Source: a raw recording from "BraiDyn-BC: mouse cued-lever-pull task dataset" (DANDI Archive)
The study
25 water-restricted, head-fixed mice were imaged over 15 sessions while learning to pull a lever with the right forelimb within 1 s of a tone and hold it for water. The collection was made to relate cortex-wide activity to movement and to behavioural change during learning.

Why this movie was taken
It is one excerpt of many, not chosen for its content. Awake female VGluT1-Cre::Ai162 mouse VG1-GC#52, day 9; GCaMP6s in excitatory neurons, wide-field through intact skull (population signal, not single cells). Left panel: blue-excited fluorescence. Right: blue minus violet dF/F against each pixel's 25th percentile in the clip, -6.9% (black) to +27.4% (white); some blood-flow signal remains on vessels. Olfactory bulbs top, visual cortex bottom, left hemisphere left. 199 frames, 0-59.4 s, each averaging 9 raw frames (about 0.3 s), so faster changes are blurred. Scale not recorded. Tones (0.2 s): 3.8 s (successful pull, water 4.3 s), 38.5, 43.9, 55.7 s (missed), 50.3 s (pull too short). Lever pulls: 4.1-6.6, 7.2-7.6, 11.8-12.7, 17.5-18.0, 22.0-22.5, 26.9-27.3, several 30.0-33.5, 46.0, 50.7-50.9 s. Licks accompany most pulls until 27.3 s and that at 50.7 s; also 54.3-54.5 s. Body movement is highest at 32-36 s.

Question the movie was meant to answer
Does activity across dorsal cortex change around tones, pulls, licks, water or body movement, and where and when?

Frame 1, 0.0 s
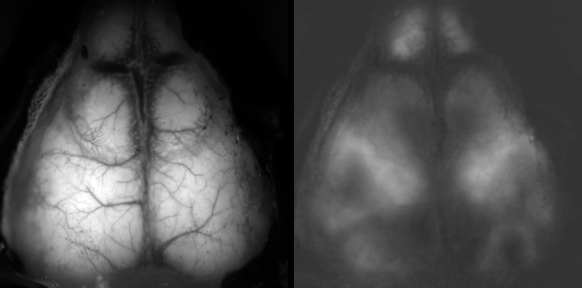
The system is the dorsal cortex of an awake, head-fixed mouse, with the olfactory bulbs in front, then frontal and motor cortex, somatosensory cortex, and visual cortex behind, with retrosplenial cortex along the midline. VGluT1-expressing excitatory neurons carry GCaMP6s, so when they fire, calcium enters and fluorescence rises. Each pixel pools many cell bodies and neurites, and the sensor's slow decay outlasts the spikes. The raw view shows the vessels, whose blood absorbs light; the violet subtraction removes most, but not all, of that effect. In other work, pulling and licking engage motor and somatosensory areas in both hemispheres, and spontaneous movement recruits much of the cortex. This excerpt tests whether tones, pulls, licks and water do so here.

No tone or pull has yet been logged, but the cortex is not silent. Excitatory populations are raised above their own low level in a roughly symmetric oblique band in each hemisphere, probably limb and trunk somatosensory cortex, while a patch lateral to the left band, perhaps whisker cortex, is less active. The olfactory bulbs are also active, possibly with sniffing. Frontal cortex is modestly raised, and midline and medial posterior cortex stay near baseline. This pattern could reflect unlogged small movements, spontaneous activity, or calcium lingering from earlier events.

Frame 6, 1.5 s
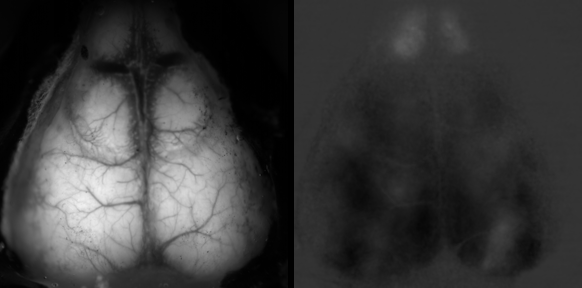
Excitatory firing has dropped across most of the dorsal cortex, with no tone or logged pull to account for it. The somatosensory bands in both hemispheres fade steadily over about 1.5 s, and lateral and posterior cortex ends below its own 25th-percentile level. The smooth fall fits GCaMP6s signal clearing after a burst that was already ending when the clip began, which strengthens the earlier suggestion of lingering calcium. The animal may have become still, or spontaneous drive may have waned; the frames cannot separate these.

The decline is uneven. Frontal cortex drops early, while small foci at the medial and anterolateral ends of the left band, and a broader right somatosensory region, outlast it, so some populations probably kept firing longer. A strip of right posterior, probably visual, cortex stands out most at 0.6-0.9 s and then weakens. The olfactory bulbs dim but stay above baseline, suggesting a partly separate drive. Faint vessel outlines in the quiet cortex are probably residual blood signal.

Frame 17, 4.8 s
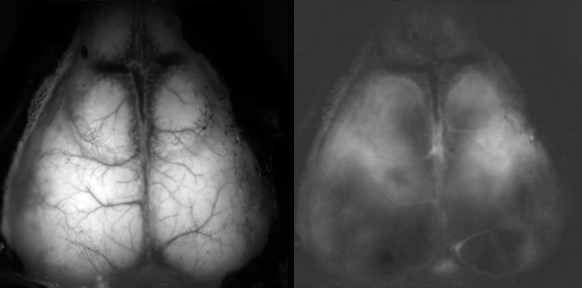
Excitatory populations in frontal, motor and anterolateral somatosensory cortex of both hemispheres become active with the rewarded trial. Just before the 3.8 s tone, lateral somatosensory, medial limb and visual cortex are deeply quiet. By 4.2 s, with the pull just begun, frontal and anterior lateral cortex rise; by 4.8 s, after water, the signal is strongest in anterolateral bands, probably forelimb and orofacial cortex, while much of posterior cortex stays low. A right-forelimb command alone would favour the left hemisphere, so this bilateral pattern probably also includes licking, posture or arousal. Tone, pull and water come too close together to separate. The bright midline sinus and branching vessels are probably residual blood signal.

Earlier, with no logged event, visual cortex fires a burst at 1.8 s, about 10% above baseline on the right and weaker on the left, just before retrosplenial, midline and medial frontal cortex peak at 2.1 s. Paired spots in probable hindlimb cortex stay low. An eye movement, visual input or a shift in arousal could start it; nothing recorded here tells which. Most of it is gone by 2.7 s, so the slower initial fade probably reflected tapering firing as well as sensor decay.

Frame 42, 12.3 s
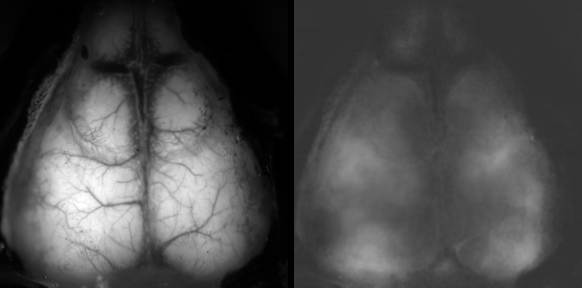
Excitatory populations pass through a rewarded-trial response, a quiet phase, and a different pattern with the untoned pull at 11.8 s. During the long pull, activity spreads back through somatosensory cortex by 6.0 s. Between its release at 6.6 s and the brief 7.2 s pull, the medial, probably hindlimb, ends of the paired oblique bands rise again, from about 11 to 15%, while frontal cortex weakens. A second rise means renewed firing, perhaps from limb feedback or posture, rather than slow sensor decay. By 9.9 s, with no logged pull, most cortex is low, and left lateral posterior cortex is lowest.

The olfactory bulbs rise after water, stay high at 8.4 s as cortex fades, then decline, supporting a partly separate drive, perhaps sniffing.

At 11.1 s, before the 11.8 s pull, left lateral somatosensory cortex, possibly whisker cortex, and posterior, probably visual, cortex are already rising while paired medial limb spots stay near baseline. By 12.3 s both hemispheres are active, with posterior cortex strong, unlike at 4.8 s. Pulling therefore does not evoke one fixed map; arousal, whisking or unlogged movement may contribute.

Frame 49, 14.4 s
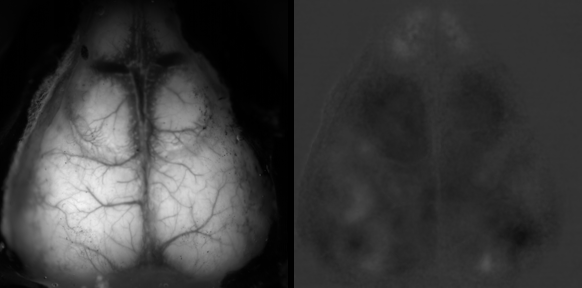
Excitatory activity shifts into the limb and trunk bands as the pull ends, with visual cortex still strong, then collapses across the cortex. Around lever release at 12.7 s, the oblique somatosensory bands sharpen and extend into their medial, probably hindlimb, ends, which had been low before the pull. They peak near 12.9-13.2 s as frontal cortex weakens. The bands also outlasted frontal activity around the 7.2 s pull, so limb feedback or postural adjustment is plausible, though sensor lag blurs the timing. Left visual cortex peaks at 12.6 s, above the bands, and is still among the most active sites at 13.5 s, so this response is not only a limb one.

The olfactory bulbs brighten strongly from 12.6 s, near the end of a lick bout, and remain high at 13.8 s while cortex fades, again without logged water, so sniffing is a better guess than reward.

Between 13.2 and 14.1 s most cortical signal is lost, fast enough to suggest that firing stopped broadly and calcium then cleared. By 14.4 s frontal and right lateral posterior cortex are lowest, possibly exaggerated by residual blood signal. Faint left lateral patches and a small right posterior, probably visual, focus persist.

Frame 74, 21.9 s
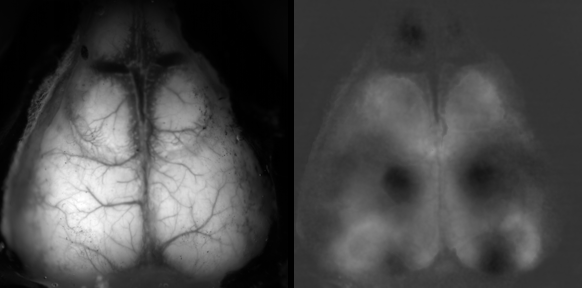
Excitatory populations run through repeated posterior and midline bursts, only some of them near a pull. At 15.0 s, with no event logged, visual cortex lights up on both sides with retrosplenial cortex; midline and frontal cortex follow at 15.3-15.6 s while the paired limb spots stay low, the order seen near 2 s. All has collapsed by 16.8 s. At 17.4 s, about when the untoned pull starts, both visual cortices burst again, to about 12%, while somatosensory cortex is still below baseline; anterolateral and limb bands follow and peak at 18.3-18.6 s, after release, fitting feedback from the pull or licking. Visual cortex then falls far below baseline by 19.5 s, when a left anterolateral focus still lingers.

The midline pattern flickers back from 20.1 s and surges at 21.3-21.6 s with lateral posterior, probably higher visual, cortex; frontal cortex joins at 21.9 s, at the edge of the next pull. Preparation or arousal could drive it, but the unpaired 15 s burst argues against a simple movement command.

The olfactory bulbs peak at 18.9 s, after the bands, and the left dips below baseline from 20.4 s as the midline rises, further evidence of separate drive.

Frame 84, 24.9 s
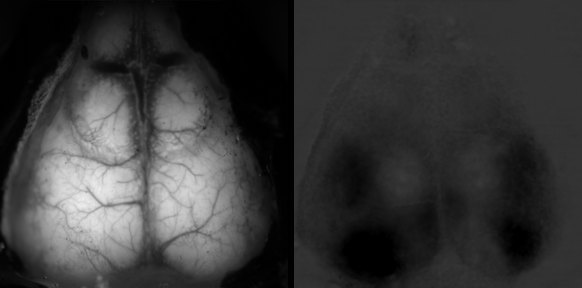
Excitatory activity passes from the midline pattern into the limb bands as this untoned pull ends, then collapses; the late bands and collapse repeat the end of the 11.8 s pull, though that one had no midline prelude. By 22.5 s, midline and retrosplenial cortex have weakened while anterolateral, probably forelimb or orofacial, cortex is active on both sides. The paired limb spots, deeply quiet just before pull onset, become among the strongest sites by 23.1 s, about 0.6 s after release, as frontal cortex fades. This recurrence strengthens the case for limb feedback or postural adjustment. The right band is stronger, so a right-forelimb command alone does not explain it.

The left lateral, possibly whisker, patch stays low inside an active surround. Right posterior, probably visual, cortex lights up late and persists through 24.0 s.

The olfactory bulbs peak at 23.7 s, some 0.6 s after the bands, and are near baseline by 24.9 s, perhaps a post-pull sniff. By then firing has probably stopped broadly: lateral and posterior cortex are far below baseline, possibly deepened by residual blood signal, with only faint limb patches left.

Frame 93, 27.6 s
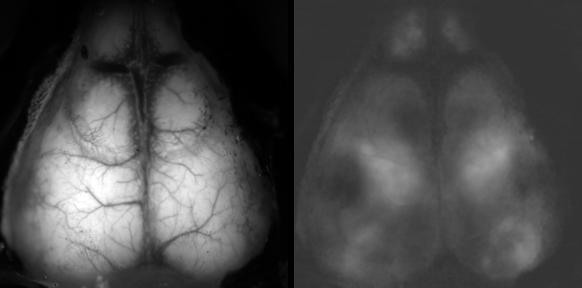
Excitatory populations run through the midline-to-limb sequence again, now around the 26.9-27.3 s untoned pull. After the last limb patches fade, retrosplenial and frontal cortex rise together by 25.8 s, about 1 s before the pull, and peak at 26.1 s. The paired limb spots then sink below their surroundings, suggesting reduced firing there, though residual blood signal could contribute. By 26.4-26.7 s retrosplenial cortex is weakening while bilateral frontal foci persist, so these areas are not one unit. In other work, anterior lateral motor cortex carries preparatory activity before licking (PMC10620095); preparation is plausible here, but so is arousal. Visual cortex stays low, unlike before the two previous pulls, so a visual burst is not a required prelude.

At 27.0 s, during the pull, activity spreads into the limb bands, which dominate both hemispheres by 27.6 s, just after release, together with lateral posterior, probably visual, cortex. The left lateral, possibly whisker, patch stays low. The steep rise favours fresh movement or touch input over lingering calcium. The olfactory bulbs, below baseline until 26.4 s, brighten alongside the bands, consistent with sniffing tied to this action.

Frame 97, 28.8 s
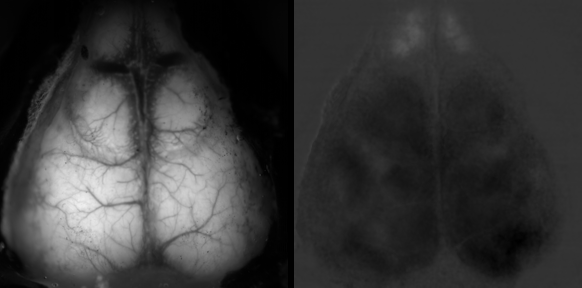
Excitatory firing shuts down across the cortex within about 1 s of the limb-band peak, closing this midline-to-limb sequence. The bands hold through 27.9 s, about 0.6 s after release, then collapse by 28.8 s. Their medial, probably hindlimb, ends fade first, while small anterolateral foci, probably forelimb cortex, outlast them on both sides until 28.5 s. Forelimb input may therefore have ended last, although the most strongly driven sites would also take longest to clear calcium.

Right posterior, probably visual, cortex starts to fall before the bands: its centre dims by 27.9 s, leaving an active lateral rim, and it ends as the deepest low. That differs from its late persistence at 24.0 s, so its timing is not tied rigidly to the pull. Blood flow responding to the preceding burst could exaggerate the undershoot.

The olfactory bulbs peak late, at 28.2 s, and have lost about half their signal by 28.8 s while staying above baseline, so their drive, perhaps continued sniffing, outlasts the cortical burst.

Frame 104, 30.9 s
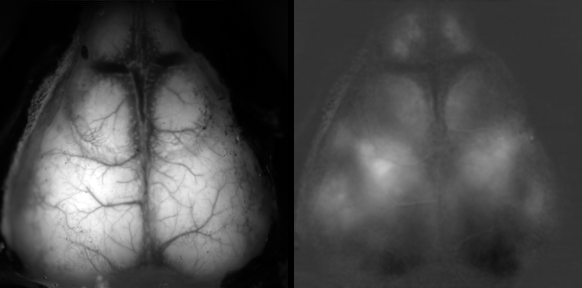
Excitatory firing restarts in frontal cortex and then moves into the limb bands as a run of untoned pulls begins. After a quiet spell, paired anterolateral frontal foci emerge by 29.4 s, about 0.6 s before the first logged pull, while the rest of the cortex is near its lowest. By 30.0 s frontal cortex is strongly active on both sides and the paired medial limb spots remain deeply low. No licks are logged here, so licking cannot easily explain this frontal lead; motor preparation is plausible, but so is arousal or unlogged movement.

The left hemisphere leads behind frontal cortex: a far lateral somatosensory patch rises at 30.0 s and the band, probably forelimb cortex, at 30.3 s beside the low spot, while the right band follows by 30.6-30.9 s as frontal activity fades. Left-first recruitment fits right-forelimb use and feedback, with later bilateral spread perhaps from posture.

Retrosplenial cortex rises only weakly and medial posterior, probably visual, cortex stays low, so the midline pattern is not a required prelude. The olfactory bulbs dim by 30.0 s, then recover with the bands.

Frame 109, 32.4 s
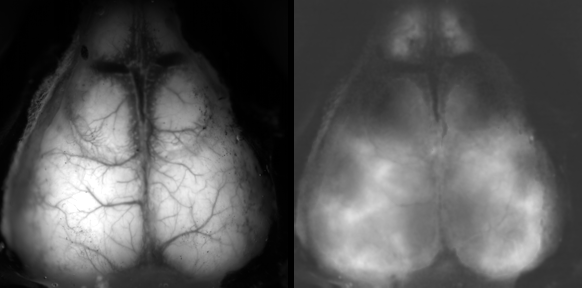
Excitatory activity spreads backward from the limb bands into lateral and posterior cortex during the run of untoned pulls, becoming a broad posterior state rather than collapsing as after single pulls. The bands stay active on both sides throughout, probably because repeated pulls renew limb input. A right lateral strip strengthens by 31.2 s. Posterior, probably visual, cortex, still below baseline on the right at 30.9 s, recovers from its lateral edge and a small right focus at 31.5 s, and is strongly active on both sides by 31.8-32.4 s. In other work, running onset briefly depolarises primary visual cortex (PMC5883328); a similar state change is plausible here, since the rise begins just before the strongest body movement at 32-36 s.

Lateral frontal cortex meanwhile falls back to about baseline, so continued pulling does not require sustained high frontal activity. Retrosplenial cortex rises only moderately, and the left lateral, possibly whisker, patch stays weaker than its surround. The olfactory bulbs brighten and level off by 31.8 s, perhaps with sniffing.

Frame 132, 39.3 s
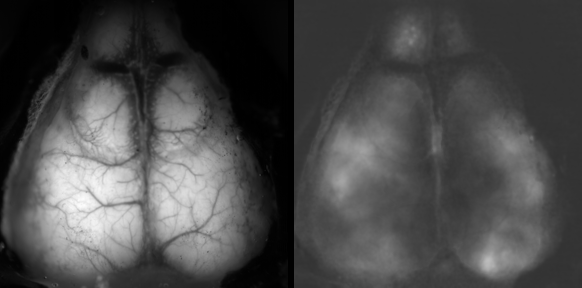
Excitatory activity spreads outward from the limb bands into lateral somatosensory cortex while body movement is still vigorous, and then fades over several seconds instead of collapsing as after single pulls. The left limb band peaks near 34.2 s, about 0.7 s after the last pull. By 34.8 s nearly all somatosensory and posterior cortex is active and frontal cortex has partly recovered, consistent with a movement or arousal state. The medial limb areas quieten from then on. The left lateral patch, weaker through the pull run, doubles between 33.9 and 34.8 s and then stays among the most active sites, perhaps through whisking as limb input wanes.

Right posterior, probably visual, cortex stays strong until 38.1 s, beyond the strongest body movement, then shrinks to a small focus. The right olfactory bulb dims before the left, which briefly falls below baseline at 38.4 s; the two bulbs can therefore part company, for unknown reasons.

After the missed 38.5 s tone, left frontal cortex rises from about 4 to 8% at 38.7 s, with smaller rises in right frontal and lateral somatosensory cortex, and is subsiding by 39.3 s. A tone response is possible, but one trial cannot separate it from spontaneous firing. The limb bands keep falling, as expected without a pull.

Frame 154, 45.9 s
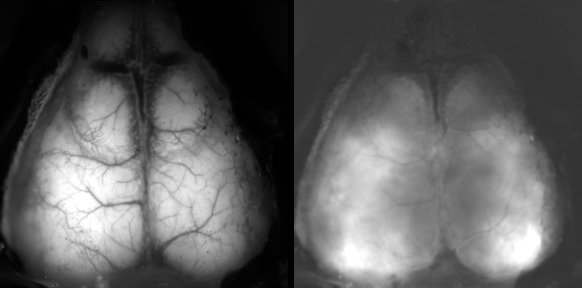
Excitatory populations idle in small, shifting patches for about 5 s, then build up across nearly the whole dorsal cortex over the second before the 46.0 s pull. Lateral somatosensory cortex stays modestly active on both sides at 40.5-42.6 s, while lateral visual areas dip and recover. By 43.5 s most of this has faded and the limb and parietal areas lie below baseline, with frontal cortex at about baseline. Visual cortex then bursts on both sides at 43.8 s, more strongly on the right. The missed 43.9 s tone falls in the same 0.3 s, but similar visual bursts came without tones, so neither the tone nor chance can be excluded.

No distinct frontal response follows that tone. Lateral somatosensory cortex climbs steadily from 44.4 s, and by 45.0 s, about 1 s before the pull, it and visual cortex are clearly active.

By 45.9 s lateral somatosensory and posterior visual cortex are strongest in both hemispheres, frontal cortex only moderate. This breadth and the early start suggest arousal, whisking or unlogged movement more than a forelimb command. The olfactory bulbs are near baseline as cortex surges, so their drive is not simply global arousal.

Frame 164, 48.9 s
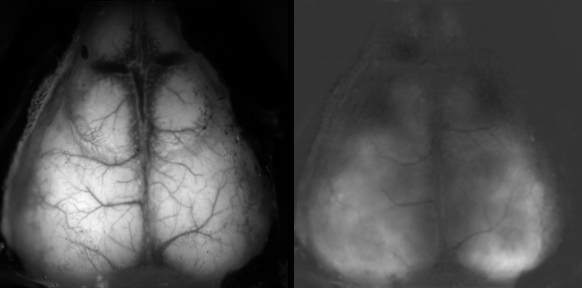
Excitatory firing spreads into the medial limb areas after the 46.0 s pull, then wanes over about 2 s, sparing lateral cortex longest. The right medial patch, weaker than its surround at pull onset, fills in by 46.5-46.8 s and both hemispheres' limb and trunk areas are active, again consistent with limb feedback following the action. Frontal cortex stays modest throughout.

From 47.4 s the medial and midline areas quieten, while lateral somatosensory cortex briefly regains strength at 48.3 s on both sides, too late for simple calcium clearance from the pull. Whisking or continued arousal could sustain it. By 48.9 s it has weakened, lateral frontal cortex is below baseline, and right posterior, probably visual, cortex is the strongest site. This slower, lateral-last fade resembles that after the vigorous movement more than the collapses after earlier single pulls.

The olfactory bulbs rise only slightly, to about 4% for a single 0.3 s sample at 46.5 s, far less than after earlier pulls. No licks are logged here, so the strong bulb flares may depend on licking or sniffing that was missing this time.

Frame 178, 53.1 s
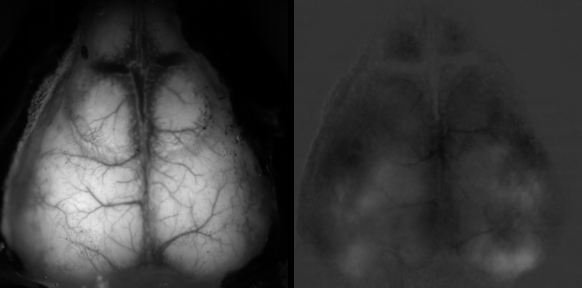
Excitatory populations answer the short, unrewarded pull with a sharp burst in which frontal cortex leads slightly and the limb bands become far stronger. By 49.5 s most activity has waned, apart from right visual cortex. Frontal areas are slightly raised by 50.1 s, mostly before the 50.3 s tone, and do not rise further at 50.4 s, while the limb areas stay low. Preparation or arousal fits this better than a tone response.

By 51.0 s, just after release, frontal cortex and both limb bands are active. Frontal cortex peaks near 51.3 s and the bands near 51.6 s, strongest on the left, as right-forelimb feedback would predict, while frontal cortex starts to weaken. No water was logged, so reward is not required. The olfactory bulbs switch from below baseline to bright by 51.6 s, perhaps a sniff after the pull.

Frontal cortex falls below baseline by 52.5 s and the bands nearly vanish by 53.1 s, restoring the earlier single-pull collapse. Right posterior, probably visual, cortex is active before, during and after the burst, but it also rises with it, from about 11 to 19%, and then fades, so a sustained drive is probably added to a shared one.

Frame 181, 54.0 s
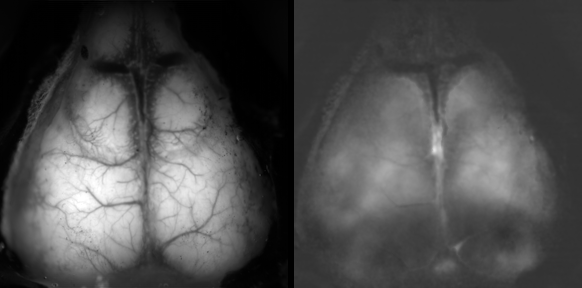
Excitatory populations in frontal and somatosensory cortex of both hemispheres fire together just before the logged licks at 54.3-54.5 s, with no tone or pull to drive them. The cortex is still quiet at 53.4 s, rises slightly by 53.7 s, and becomes broadly active by 54.0 s. Frontal areas and the limb bands, including their medial parts, climb almost in step, unlike the frontal lead around the short pull. Lick preparation is plausible, but the breadth suggests a postural movement, whisking or arousal as well.

The activity stops at a fairly sharp posterior border, leaving retrosplenial and visual cortex at about 5% or less while the limb bands reach 10-15%, so this is not a uniform cortex-wide state. The small right visual focus stays weakly active without joining the burst, again suggesting partly separate drive. The bright midline sinus, as at 4.8 s, is probably residual blood signal.

The olfactory bulbs sink to a clear low at 53.4 s and only return near baseline by 54.0 s, so no sniff-like flare accompanies this burst yet.

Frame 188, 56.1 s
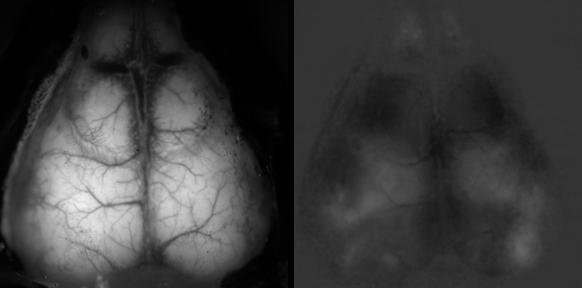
Excitatory firing peaks in the limb and trunk bands of both hemispheres around the 54.3-54.5 s licks, then wanes from front to back. The bands, including their medial parts, outgrow frontal cortex, peak at 54.6-54.9 s and are still strong at 55.2 s, when lateral frontal cortex has faded. The frontal-to-limb order is therefore partly kept, in how the areas fade rather than in how they start. Since no pull is logged, these bands cannot report lever feedback alone; a postural or limb movement accompanying the licks is more likely.

The olfactory bulbs begin to rise at 54.3 s and are bright by 54.6-55.5 s, so the flare missing at 54.0 s came late, perhaps as a sniff after licking.

The missed 55.7 s tone arrives while firing is already falling. Lateral frontal cortex stays well below baseline and the bands keep fading through 56.1 s, showing no distinct tone response. The right posterolateral focus, probably visual, fades more slowly than the bands, suggesting partly separate drive.

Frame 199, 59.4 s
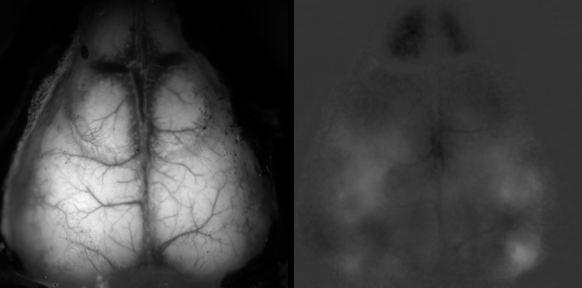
Excitatory populations return to quiet, shifting activity after the missed tone, with no pull or lick logged. The limb bands shrink by 56.7 s to faint medial remnants, clearest on the right, and the right visual focus is gone too. Paired frontal foci jump from about -3% to slightly above baseline at 56.4 s, about 0.7 s after the 55.7 s tone, are clearest at 57.0 s and persist weakly to 57.6 s. This late, small rise could be a delayed tone response, but equally preparation without action or spontaneous drive.

Posterior, probably visual, cortex falls below baseline on both sides by 57.0 s. Its right side reignites by 57.9-58.2 s alongside lateral somatosensory foci, perhaps whisker cortex, which broaden on both sides by 59.4 s. This resembles the idle lateral activity after the first missed tone.

The olfactory bulbs drop below baseline by 56.7 s, are lowest at 58.8 s and remain low as lateral cortex rises, consistent with separate drive and perhaps less sniffing.

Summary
Excitatory neurons across the dorsal cortex of this awake mouse fire in shifting regional patterns, reported as pooled GCaMP6s calcium. Around several pulls, activity passes from frontal areas, sometimes joined by midline and retrosplenial cortex, into bilateral oblique bands, probably limb and trunk somatosensory cortex. This order is clearest at 21.9-23.1, 25.8-27.6 and 29.4-30.9 s; the frontal lead is slight at 50.1-51.6 s. The bands often peak after release, fitting limb feedback or postural adjustment, and then firing collapses within about 1-2 s (14.4, 24.9, 28.8, 53.1 s). The rewarded pull at 4.1-6.6 s engages frontal and anterolateral cortex first, then more of somatosensory cortex. During repeated pulls and vigorous movement (30-36 s), activity instead spreads into lateral and posterior cortex and fades slowly. A broad, lateral and posterior response builds for about 1 s before the 46.0 s pull. Licks without a pull (54.3-54.5 s) accompany a frontal and limb-band burst. Visual cortex also bursts on both sides without logged cause (1.8, 15.0 s).

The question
Partly. Activity changes around pulls, licks and body movement, bilaterally: frontal cortex is often early by 0.3-0.9 s, limb bands later (21.9-23.1, 25.8-27.6, 29.4-30.9 s), and lateral and posterior cortex join during vigorous movement (31.8-36 s). The limb-band signal follows body movement closely (correlation about 0.8-0.9 over 2 s bins). Missed tones evoke no consistent response: a brief, mainly left frontal rise follows the first (38.7 s), a visual burst coincides with the second (43.8 s), and a weak frontal rise comes about 0.7 s after the third (56.4 s). In an earlier session of this mouse, ten ignored tones gave no consistent rise either. Water came once, too close to tone, pull and licks to isolate (4.2-4.8 s). The 54.0 s burst shows that no lever pull is needed, and 15.0-15.6 s that strong activity occurs without logged events. With few trials, 0.3 s averaging, slow calcium decay and residual blood signal, causes remain unproven.

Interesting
1. The paired medial limb spots are low while frontal or midline cortex is active, then rise around or after pulls (21.9-23.1, 26.4-27.6 s). This could mean reduced limb firing before action, then feedback; in other work, orofacial cortex is briefly suppressed while mice withhold licking (PMC8285666). Moderately sure of the order, unsure of suppression. Test: align many trials to limb video, map limb areas by touch, and correct fully for blood signal.

2. The olfactory bulbs often flare 0.3-0.6 s after the limb bands (18.9, 23.7, 28.2 s), barely respond to the lick-free 46.0 s pull, and stay low while lateral cortex is active (59.4 s). Sniffing may be linked to action; in awake mice, sniff timing predicts bulb output activity (PMC3610170). Fairly sure of the lag, unsure of the cause. Test: record breathing, and block the nostrils.

3. Visual cortex fires abrupt bilateral bursts, often with retrosplenial and midline cortex, whether or not a pull follows (1.8, 15.0, 17.4, 21.6 s), and the same mouse shows such bursts at rest away from any pull. At other times it follows lateral somatosensory activity (31.8-36, 45.9 s). Eye movements, visual input or arousal could drive them. Sure of the bursts, unsure of the trigger. Test: map visual areas, track pupil and eye, and repeat in darkness.

